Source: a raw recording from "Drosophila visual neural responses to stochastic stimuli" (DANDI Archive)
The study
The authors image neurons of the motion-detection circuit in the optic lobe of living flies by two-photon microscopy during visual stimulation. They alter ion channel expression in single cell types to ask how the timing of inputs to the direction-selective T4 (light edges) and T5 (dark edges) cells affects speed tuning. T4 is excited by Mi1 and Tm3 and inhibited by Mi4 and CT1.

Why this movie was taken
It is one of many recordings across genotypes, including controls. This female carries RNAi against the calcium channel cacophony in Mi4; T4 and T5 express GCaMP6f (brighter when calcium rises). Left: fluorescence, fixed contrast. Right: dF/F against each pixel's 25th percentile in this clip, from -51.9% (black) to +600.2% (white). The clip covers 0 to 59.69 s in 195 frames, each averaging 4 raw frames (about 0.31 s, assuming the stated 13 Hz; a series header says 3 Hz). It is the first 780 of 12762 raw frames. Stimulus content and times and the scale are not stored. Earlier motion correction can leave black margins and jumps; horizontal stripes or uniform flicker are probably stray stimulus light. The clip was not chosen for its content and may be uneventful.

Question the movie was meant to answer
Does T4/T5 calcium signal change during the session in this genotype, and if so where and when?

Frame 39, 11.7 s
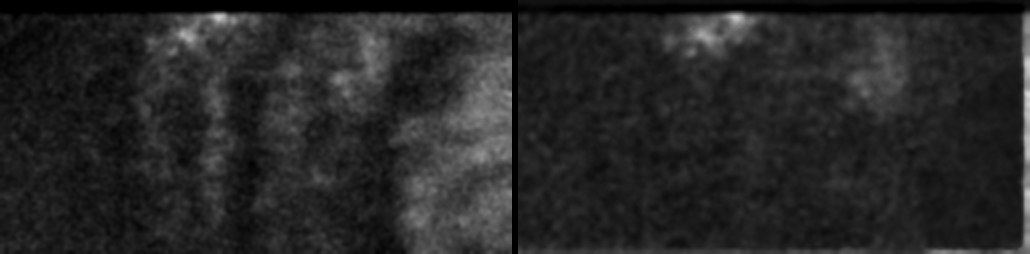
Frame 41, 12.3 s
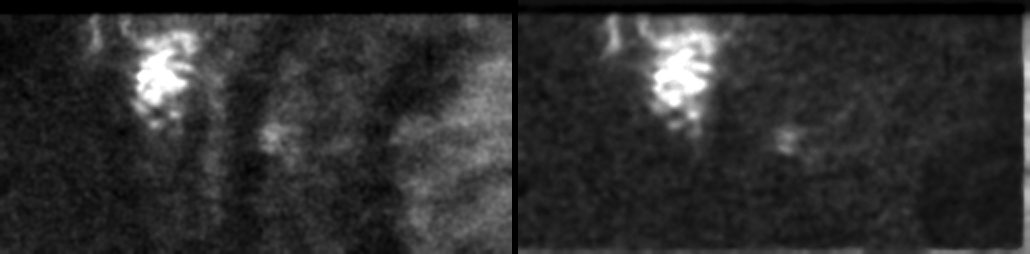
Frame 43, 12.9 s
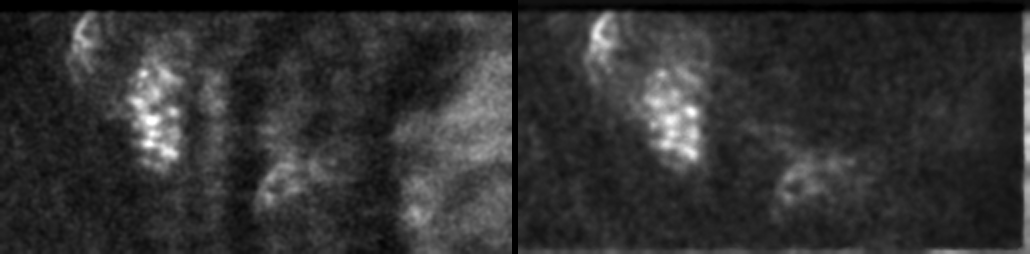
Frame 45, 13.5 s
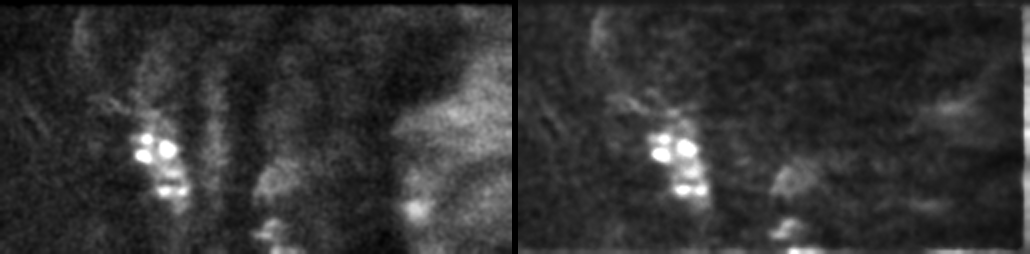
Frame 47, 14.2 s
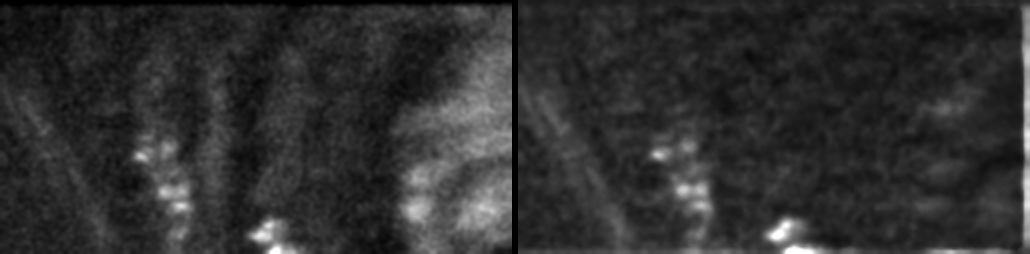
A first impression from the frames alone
The active fibres appear to take one orientation in rising-light episodes and the opposite slant in the presumed dark-edge episodes. Seen in frames: at 14.2, 32.3, 33.2-35.7, 57.8 and 59.7 s, around rising light, the parallel lines come nearer the layers toward the end of view where the episode 3 and 4 waves start. At 23.7, 25.5, 46.8 and 47.7 s (episodes 2 and 4) they slant the other way: a line or branching bundle leaves the active terminals and diverges toward the far edge of view. At 25.5 and 45.8 s a bright patch lies at that far edge at nearly the same place. The slant follows presumed edge polarity, not wave direction, because episodes 1 and 3 run opposite ways. Inference: T4 and T5 cell-body fibres, or their somata, may be spatially separable here, so fibre path could tell apart two cell types that share one indicator. Caution: two episodes per polarity, tissue shifts during episodes, and a faint line of the first orientation at 52.6 s in the dark period.

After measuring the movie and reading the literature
Light- and dark-edge fibres take different routes
When the screen seems to brighten, one set of nerve fibres lights up beside the fly's motion centre, and when it seems to darken another set on a different route does, in 3 of 6 flies measured, as expected from the known wiring of two kinds of motion cell.

What cannot be tested here comes first: there is no stimulus log, no single-type driver and no depth measurement. Polarity is inferred from stray light, and cell type from published anatomy. A held-out test of polarity maps succeeds in 3 of 6 movies and fails in 3.

T4 and T5 share this indicator and their endings share the lobula plate layers. The first reader saw the thin lines beyond the layers slant one way in brightening episodes and the other way in darkening ones. In this movie that is real for 4 of 4 complete episodes. Four waves alternate bright and dark; the first two sweep one layer downward, the last two its neighbour upward. All 29 frames beyond 0.18 on the slant index have the predicted sign, but that threshold was mine: at 0.15, 2 of 9 dark-window frames are wrong. Lower-zone fibres lie near 60 degrees in bright phases and near -38 in dark ones; the second dark episode is weak, and upper fibres run near vertical. Episodes 1 and 2 share layer and direction yet differ in slant, so direction alone does not set it. A far-edge patch responds in both dark episodes and hardly in bright ones.

The explanation needs correcting. Soma-like bodies lie on the opposite side, so the zone is most simply the second optic chiasm. There T4 fibres run between lobula plate and medulla layer 10 in bundles, and T5 fibres between lobula plate and lobula layer 1 in sheets. The lines may be axons, and the patch is better read as T5 dendrites than somata.

Two of five other flies, both controls, repeat polarity-sorted routes on held-out episodes. In one, crossing families separate: steep/shallow energy is 2.9 and 1.8 in bright phases and 0.45 and 0.24 in dark ones. In the other, a margin band lights only in bright phases. A CT1 fly shows a bright-only band but fails the held-out test. One Mi4 fly shows both slants in bright phases and its maps do not follow polarity; another is too noisy.

Averaging four frames blurs waves but does not explain crossing thin lines; I measured fluorescence, not the dF/F panel. The excerpt, about 6% of the recording, leaves two complete episodes per polarity. The knock-down is not needed. The source paper could not be opened. The nearest opened paper, PMC6797552, gives the anatomy; a live view of it is all that is left as new. It is attractive but expected.

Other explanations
1. Edge position or direction on one curved fibre set (probability 0.1). For: fibres curve; rec_15983180 shows both slants in bright phases and its maps for ON2 and OFF1 correlate 0.43, more than either same-polarity pair. Against: ON1 and OFF1 share layer and direction in the main movie but not slant; crossing families sort by polarity in rec_15982730.
2. Depth or tissue shift (0.06). For: ON1 somatic-region correlation is lower (0.87), vertical shift drifts from +4.3 to -3.8 px, depth unmeasured. Against: correlation 0.93 in OFF1, ON2 and OFF2; shifts pair by time (ON1 +3.4 with OFF1 +4.3; ON2 -0.4 with OFF2 +0.2), not polarity.
3. Stray light, averaging or display artefact (0.02). Four-frame averaging (0.31 s) can blur a moving wave and weaken fine lines, and percentile dF/F could alter contrast, but I measured the fluorescence panel; neither predicts thin crossing lines sorted by polarity. Lit plateaus have index near 0. Single-plane frames, not a projection, as far as the record says. The clip is only the first 780 of 12762 raw frames, which limits sample size.
4. Mi4 knock-down effect (0.02). Against: clearest in two Mi1 controls.

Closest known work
Nearest, PMC6797552 (opened, passages read): EM of the second optic chiasm. Same: T4 neurites in bundles between medulla and lobula plate, T5 in sheets between lobula and lobula plate, somata in lobula plate cortex. Differs: fixed anatomy, no activity. Left as new: seeing polarity-sorted routes by calcium imaging in one plane, in 3 of 6 movies.
PMC5582866 (opened, passages read): T4 ON, T5 OFF, four direction layers. Differs: no chiasm fibres in the passages read.
PMC5047565 (opened, passages read): two-photon maps of T4/T5 terminals in the lobula plate. Differs: gratings, terminals only.
PMC4496578 (not opened, abstract only): T4/T5 as ON/OFF edge pathways.

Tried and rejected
Signed slant index in other movies: uninformative in rec_15982221 (coherence at most 0.07); confounded in rec_15983180 (quiet means -0.23 to +0.03, dark -0.08 and -0.16); inconsistent in rec_15983302 (OFF1 -0.09, OFF2 +0.09); not discriminating in rec_15982730, where both polarities are positive, so an energy ratio was used. rec_15983302 top-left dark response: OFF1 +32, OFF2 +2.4, quiet SD 7.9, not counted. rec_15982730 bottom strip: ON1 +39, ON2 +15, OFF2 +8, SD 4, so only mainly bright-phase. rec_15982887 dominated by stray light. Held-out maps fail in 3 of 6.

